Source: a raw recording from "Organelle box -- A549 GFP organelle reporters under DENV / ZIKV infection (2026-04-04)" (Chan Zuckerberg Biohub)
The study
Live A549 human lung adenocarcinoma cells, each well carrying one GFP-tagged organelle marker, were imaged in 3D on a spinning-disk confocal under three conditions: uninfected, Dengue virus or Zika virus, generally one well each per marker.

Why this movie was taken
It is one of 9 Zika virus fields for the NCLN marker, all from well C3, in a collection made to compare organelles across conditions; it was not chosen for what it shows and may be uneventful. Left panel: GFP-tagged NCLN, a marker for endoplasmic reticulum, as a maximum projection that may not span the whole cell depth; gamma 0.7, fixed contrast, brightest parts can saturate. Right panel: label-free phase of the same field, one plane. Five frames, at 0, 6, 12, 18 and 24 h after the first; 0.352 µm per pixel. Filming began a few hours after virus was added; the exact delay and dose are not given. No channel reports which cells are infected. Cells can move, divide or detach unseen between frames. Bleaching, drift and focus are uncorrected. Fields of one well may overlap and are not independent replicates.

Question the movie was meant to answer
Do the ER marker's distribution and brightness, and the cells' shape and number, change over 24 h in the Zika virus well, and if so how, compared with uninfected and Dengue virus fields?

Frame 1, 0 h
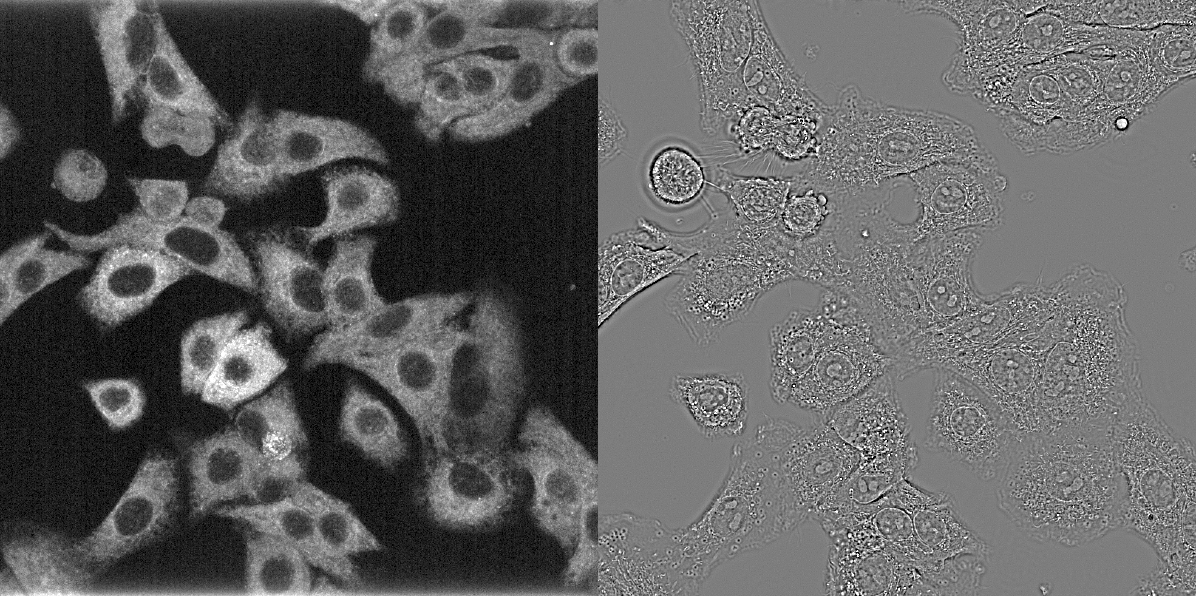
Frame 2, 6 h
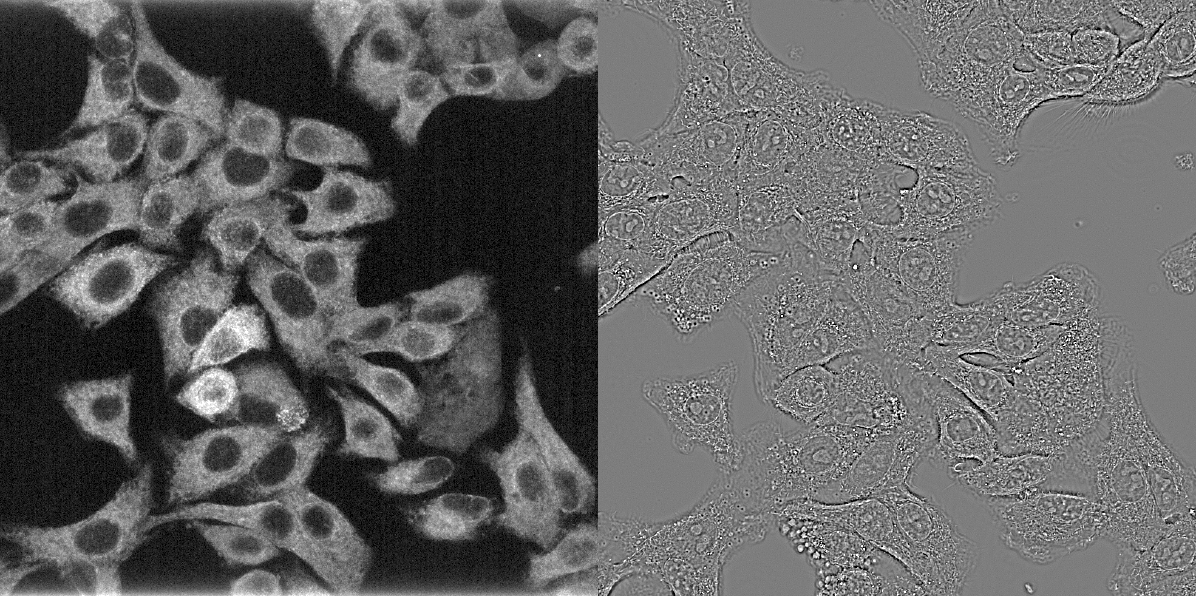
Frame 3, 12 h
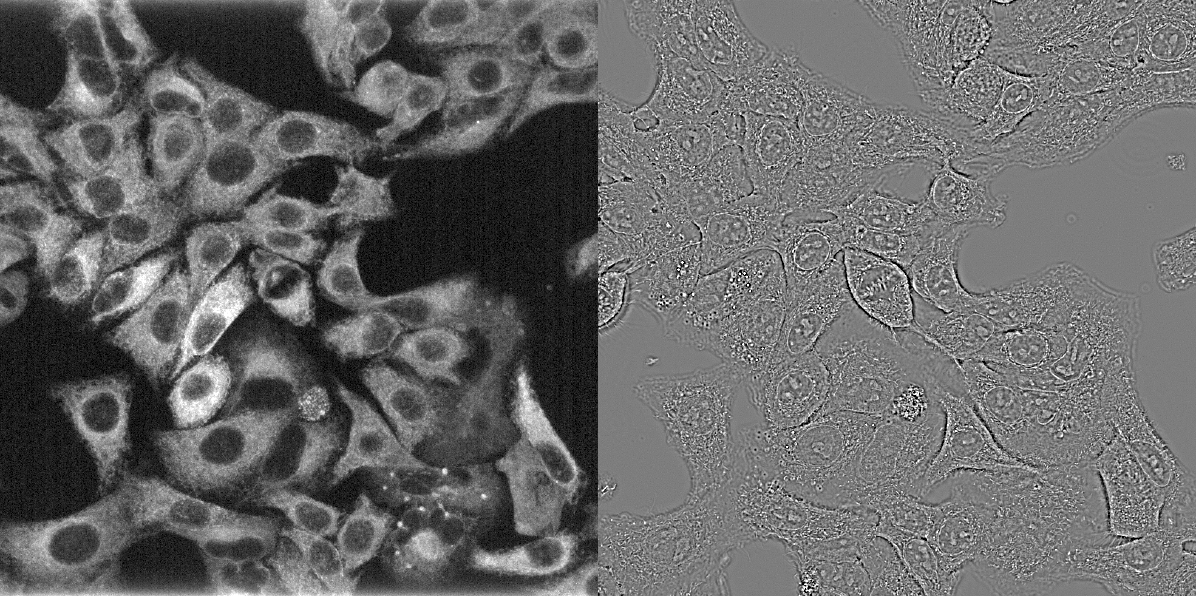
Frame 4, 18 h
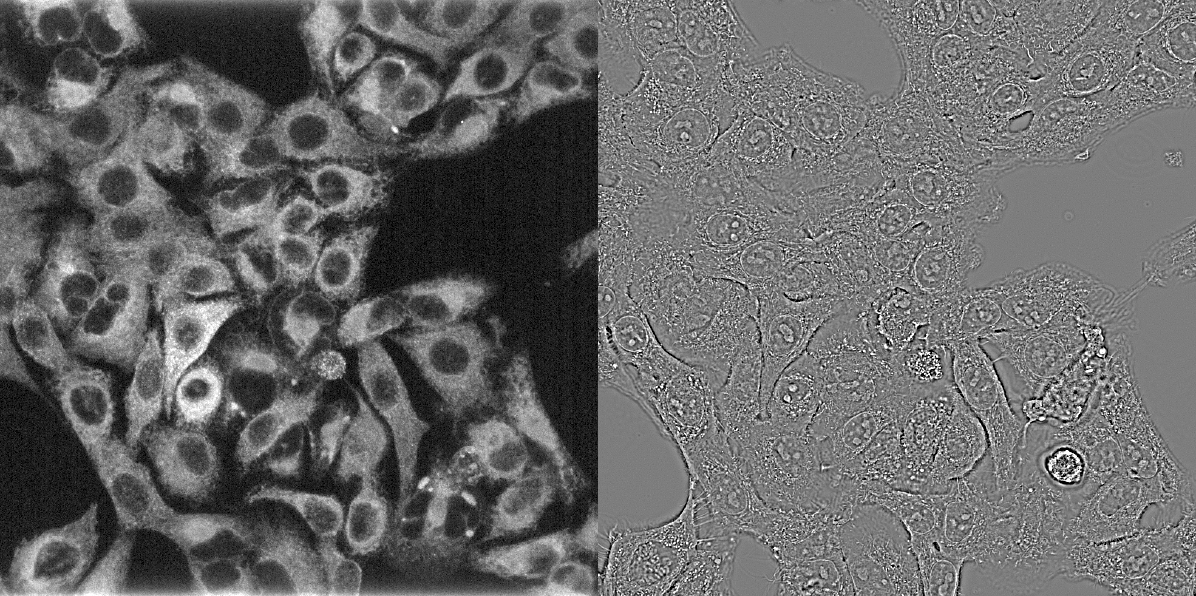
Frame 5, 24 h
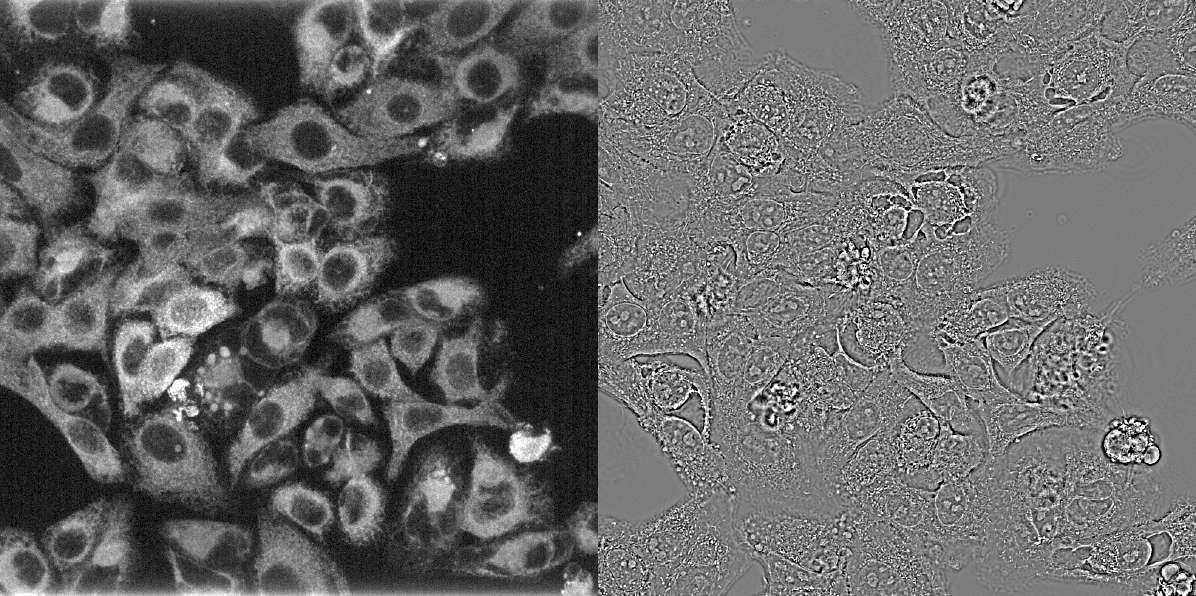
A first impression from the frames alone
A nicalin mass becomes enclosed by a curved or ring-like nicalin-free compartment. Seen: at 18 h a dense nicalin mass is cupped by a dark curved compartment. By 24 h the mass is central, with a dark zone around it and only a thin outer nicalin rim. Known: Zika gathers ER beside the nucleus and can indent it, and faulty mitotic exit can give ring-shaped nuclei. Inference: full enclosure goes beyond a bean-shaped dent. The dark ring could be a toroidal nucleus, a large vacuole around condensed ER, or a cell-in-cell structure. A mitotic cell lay close by at 12 h, so trapping of ER during nuclear reassembly is possible, but identity across the gap is not secure.

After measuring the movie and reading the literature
Apparent ring around ER mass is two things
In one cell of a Zika-treated well, a clump of endoplasmic reticulum looks ringed by darkness, but one side is probably an ordinary dented nucleus and the other a smooth clear space, so it is probably the known Zika ER clump beside a bean-shaped nucleus and not a ring-shaped nucleus.

The tests that would decide this, a DNA or lamin label, a membrane label, a viral marker and the z-stack, cannot be run here. The claim concerns 1 cell in 2 frames.

The object is real. In the Zika-well field a dense mass of NCLN-tagged ER sits in the middle of a rounded cell at 18 and 24 h, with dark territory around most of it and a thin outer NCLN line. The mass is about 2.5 to 3 times brighter in grey level than that territory.

What is not supported is a single enclosing compartment. At 24 h the upper-right part is a lobe with its own NCLN rim and nucleolus-like bodies. The left part is smooth, lacks a visible nucleolus and has refractile edges. Its phase SD, 22, was below 9 of 9 nuclei sampled with the same shape in that frame. Against this, 1 of 12 nuclei at 18 h was equally smooth, a 2 px shift raised the crescent to 35, and at 18 h the two parts do not differ in texture. Their GFP levels are close, so a maximum projection could merge them, or structures at different heights, into a ring. The lower-right side is not dark (about 104).

My reading, about 70%, is an ER mass denting an ordinary nucleus on one side with an ER-poor clear zone on the other. The first half recurs: in label-masked, shuffled 24 h tiles I scored masses beside dented nuclei in 3 of 3 Zika fields (5, 3 and 2 cells), 1 of 1 Dengue field (1 cell) and 0 of 2 uninfected fields. Only the target scored as ringed. These are one well per condition, and I had seen the fields before, so this is a description and not a test of a viral effect. ZIKV_6 shows a clear horseshoe nucleus. Zika is known to gather ER beside a bean-shaped nucleus (PMC8699624), and live imaging shows ER clusters converging there (PMC10754076). That leaves nothing established as new.

The clear zone could be cleared cytoplasm, an ER-derived vacuole as reviewed in PMC6971992, a gap between cells or an entotic space, since mitosis can drive entosis (PMC5505699). The data do not choose.

A toroidal nucleus trapping ER after mitosis is unlikely, about 5%. The 12 h mitotic cell is real but lies about 16 um away and six unseen hours earlier; neither daughter can be followed. An automated ring test missed the target at 18 h and is not used. Infection of this cell is inferred. The record carries no paper.

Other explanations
Cell-in-cell (about 13%): for, smooth crescent with refractile edges around a granular body, rounded outline, crowded overlapping cells, and mitosis can drive entosis (PMC5505699); against, the nucleus appears to belong with the mass and no second crescent-shaped host nucleus was identified. Overlap only, with mass and rim from different cells in the projection (about 10%): for, a flat dim cell occupied this area at 12 h; against, mass, lobe and outline are seen together at 18 and 24 h. Toroidal nucleus, including ER trapped at mitotic exit (about 5%): for, mitotic cell near at 12 h, nucleus-like GFP level in the crescent and no texture split at 18 h; against, smooth crescent without visible nucleolus at 24 h, lower-right not closed, ancestry not traceable. GFP level alone cannot tell nucleus from clear zone. Remainder unassigned. Noise and saturation do not explain it: about 2.5-3-fold grey-level contrast at two times.

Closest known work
Nearest: PMC8699624 (opened, passages): in ZIKV-infected SNB19 cells at 24 h p.i. ER condenses into one juxtanuclear viroplasm (79% of cells), toroidal in 60% and spherical in 19%, with the nucleus typically a concave bean; same: compact ER mass and dented nucleus; differs: the viroplasm, not the nucleus, is the torus, SNB19 not A549, and no clear crescent in passages read. It also says poorly organised viroplasms can surround the nucleus after thymidine block, the reverse arrangement. Left as new: nothing established; only the unidentified clear crescent in one cell. PMC10754076 (opened, passages): live imaging of ER clusters converging into perinuclear main replication compartments of 50-300 um2; the mass here falls in that range; no ring described. PMC6971992 (opened, passages): review reporting ER-derived vacuoles and paraptosis-like death in ZIKV infection (citing Monel 2017, not opened); a possible source of the crescent. PMC5505699 (opened, passages): mitosis-driven entosis in adherent epithelium; no virus, A549 not found in passages. PMC10907354 and PMC7563411 (abstracts only): entotic vacuole and crescent host nucleus. PMC7381349 (opened, passages): ZIKV organelle changes, no such structure in passages read.

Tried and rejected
An automated test for bright blobs ringed by dark and an outer rim, all frames of six movies: at 18 and 24 h together 22 hits at >=0.75 in three Zika fields, 1 in the Dengue field and 1 in two uninfected fields, but the displayed top hits were mainly ordinary cells between gaps and dying cells, and it missed the target at 18 h (0.67). It fails its positive control, so its counts are not used. GFP darkness as a nuclear call: rejected, clear zones and nuclei overlap. Phase texture: not decisive, since 18 h did not separate, 1 of 12 nuclei at 18 h was as smooth, and a 2 px shift raised SD to 35. The automatic nuclei were not individually checked by eye. Link to the 12 h mitosis: rejected for lack of traceable ancestry.

